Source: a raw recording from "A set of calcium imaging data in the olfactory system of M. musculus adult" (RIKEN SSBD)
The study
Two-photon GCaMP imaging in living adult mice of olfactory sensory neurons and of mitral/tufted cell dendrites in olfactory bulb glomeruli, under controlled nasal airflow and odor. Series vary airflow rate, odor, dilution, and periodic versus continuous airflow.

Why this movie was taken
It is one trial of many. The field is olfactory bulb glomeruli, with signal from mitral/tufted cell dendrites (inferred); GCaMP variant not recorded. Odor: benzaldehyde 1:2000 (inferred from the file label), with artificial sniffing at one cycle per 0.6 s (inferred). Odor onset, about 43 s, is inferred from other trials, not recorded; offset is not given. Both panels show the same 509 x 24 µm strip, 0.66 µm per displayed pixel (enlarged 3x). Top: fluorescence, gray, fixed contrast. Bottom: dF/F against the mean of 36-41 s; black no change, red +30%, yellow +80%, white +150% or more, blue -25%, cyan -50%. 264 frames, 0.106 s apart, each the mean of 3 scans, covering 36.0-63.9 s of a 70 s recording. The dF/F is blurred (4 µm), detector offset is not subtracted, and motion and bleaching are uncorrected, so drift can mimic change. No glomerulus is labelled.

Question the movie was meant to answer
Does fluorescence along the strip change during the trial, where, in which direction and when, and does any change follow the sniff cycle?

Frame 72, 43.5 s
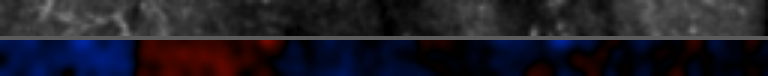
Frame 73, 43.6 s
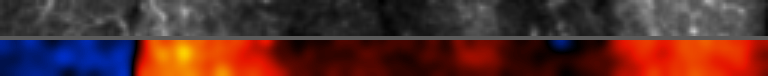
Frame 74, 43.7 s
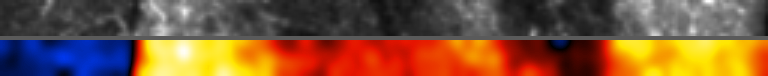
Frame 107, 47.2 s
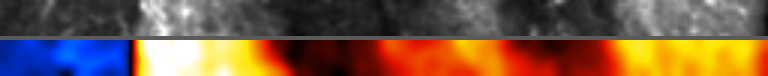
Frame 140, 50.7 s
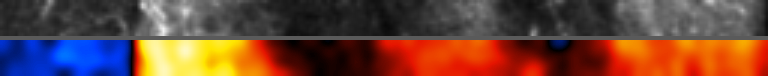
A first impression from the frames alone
Airflow rhythm of one tuft is cancelled within one sniff, without a sniff-timed ripple, and freed within one missed sniff. Seen: the branched tuft peaks at 43.3 s, misses its 43.9 s upswing and stays near 21% below its mean with ripples of about 0.5%, although its neighbours swing 25-40% every sniff. It starts to rise at 55.6-55.7 s, while the adjoining tuft is still well above rest. Inference: suppression that switches on and off within about one sniff would be expected to relax between sniffs if it were a fast tonic inhibition. Two readings remain: the cells are at a silent floor, or a phasic inhibition arrives with each airflow volley and cancels it, so that nothing is left to see between sniffs. Benzaldehyde silencing the tuft's own mechanosensitive axons would also give a flat trace.

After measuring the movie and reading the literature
Odor silences one tuft's airflow rhythm within one sniff
In one trial, a tuft that pulsed with plain airflow almost lost its pulse on the first odor sniff, stayed flat for 12 s while its neighbours pulsed, and restarted on the first sniff on which its neighbour no longer answered, which fits cells held at a silent floor but does not show what silenced them.

This is one tuft in one trial, with one onset and one release. No blank, repeat, axon, drug or reference-channel data exist here, so the timing is seen and the cause is untested.

Before odor the left, branched tuft pulses with artificial sniffing, amplitude 10-13% of its fluorescence at a 0.6 s period. Benzaldehyde (inferred from the file label) drives the neighbours from 43.53 s, just after an ordinary tuft pulse. The next pulse nearly fails: by 43.85 s the tuft lies 11 sd below its own template, with a trace of 8-23% of a normal pulse left. Its fluorescence falls with a time constant of 0.35 s, close to the decay of neighbours when odor ends, as expected if activity mostly stopped.

For nearly 12 s it stays flat. In 17 of 17 sniff windows its ripple is at most 1.5%, against at least 11% in 11 windows before odor, while neighbours swing throughout. The loss belongs to the tuft: pixel by pixel it matches the pre-odor rhythm map (r = 0.95), lateral shift is negligible, and everything returns. Averaging of three scans blurs timing by about 0.1 s but cannot erase a 0.6 s rhythm in one place only.

The 0.5-1% ripple that remains is diffuse and ignores the branches. The branch-specific part is 5-8% of normal, nearly antiphase, and within a spatial null; under about 10% the test is blind.

Is the rhythm cancelled or absent? Linear subtraction with the adjoining tuft's timing, 60-87 ms early, would leave much of the ripple. But other neighbours have matching phase and steady ripple, so well-timed cancellation is disfavoured, not excluded. A silent floor needs no matching, and I favour it. Inhibition pulsing beneath a floor would look identical.

Release is quick. The adjoining tuft's volley due near 55.5 s is the first missed, and the branched tuft rises from 55.61 s, when its own upswing is due, while the neighbour's calcium is still +129%. The first rise is about twice a normal pulse after correcting for decay, and overshoot follows. So no suppression lasting seconds remains, though a rebound mechanism is inferred.

The nearest paper opened found that suppressed mitral/tufted calcium mostly accompanies reduced glutamate input (PMC8059884), which slightly favours lost drive over lateral inhibition; rhythmic lateral inhibition was proposed from rat recordings (PMC3432043). What is left as new is the one-sniff timing in this tuft. The likely source paper could not be opened.

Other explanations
1. Linear phasic inhibition cancelling each airflow volley: about 15%, raised on rechecking. Against: if the inhibition had the adjoining tuft's timing (0.10-0.15 cycle, 60-87 ms earlier), about 0.74 of the ripple would remain at a 0.12-cycle lag, and 0.13 even at 0.02 cycle. For: other neighbours do have matching calcium phase (mid region 0.120, right 0.180, against 0.119 and 0.166 for this tuft before and after odor), synaptic relay could add the needed delay, and neighbour ripples are steady (adjoining 46 to 45%, right 20 to 18%, mid 37 to 28%), so size matching is not as hard as their falling mean level suggests. Rectified phasic inhibition reaching a floor belongs to the main reading and is not excluded.
2. Benzaldehyde inhibiting the airflow-sensitive sensory neurons of this glomerulus: live, inside the 50%; predicts flat axons. Untested.
3. Lateral inhibition: live; predicts axons still pulsing. Untested. Coincidence with the neighbour cannot separate it from odor arrival and departure.
4. Motion or focus: about 2%. Shift at most 0.15 displayed px in the tuft, post-odor structure r = 0.97; a process at x 38-50 stays visible at 0.76 of base. Axial shift not formally excluded.
5. Processing: 3-scan averaging blurs times by about 0.1 s and could hide faster ripple, but cannot erase a 0.6 s rhythm in one tuft while neighbours keep it. Blur, gamma and fixed contrast affect percentages, not presence. The 36-63.9 s excerpt omits earlier and later rhythm. Haze from neighbours explains the 0.5-1% residue.
6. Bleaching, saturation, repeated frames: excluded by recovery, at most 1.3% saturated pixels, no duplicate frames.

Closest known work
Nearest opened: PMC8059884, dual glutamate and calcium imaging of mitral/tufted dendrites in glomeruli; suppressive calcium responses mostly accompany a fall of glutamate below baseline, attributed to adaptation, receptor-level inhibition or reduced external tufted drive. Same: odor suppression of ongoing tuft signal. Left as new: only the one-sniff loss and one-sniff return of an airflow rhythm in a single tuft, not found in the passages read.
PMC6597857 (opened): inhalation-linked mitral/tufted calcium; cites reports that about a third of cells show odor suppression of ongoing activity and that suppression is commoner at 2 Hz artificial inhalation. Differs: cell bodies, slow inhalation, no release timing.
PMC3432043 (opened): rat intracellular respiration-related oscillations, some silent at rest; null discharge patterns; proposes rhythmic lateral inhibition from strongly driven neighbours. Differs: electrophysiology.
PMC3027679 (opened): rat units under controlled airflow classed synchronized, suppressive or null; no such tuft case in passages read.
PMC7378796 (opened): sniff-locking without odor in OSNs and projection neurons.
PMC7335155 (opened): antagonism in OSNs; inhibitory responses more easily seen in glomeruli.
PMC3610170 (opened): mitral/tufted glomerular imaging; nothing closer.
PMC6474342, PMC4633092: not available.

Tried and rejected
Whole-region lock-in gave a residual ripple at the tuft's own phase (0.159); not branch activity, since the map has no branch structure. Template regression gave a near-antiphase residue of 0.083, a possible trace of phasic inhibition; it falls to 0.05 with a quadratic background and lies within the spatial null. Second harmonic of the plateau: no clear peak over control periods.
Withdrawn from my first draft: that the neighbour's decline argues against cancellation (its mean falls but its ripple does not); that the first rise is 2.7 times normal (2.0 or 1.7 once decay during normal pulses is allowed for); that the first upswing is wholly absent (8-23% trace).
First registration script failed on a library option, rerun. Searches for the likely source paper failed; last search refused for budget.

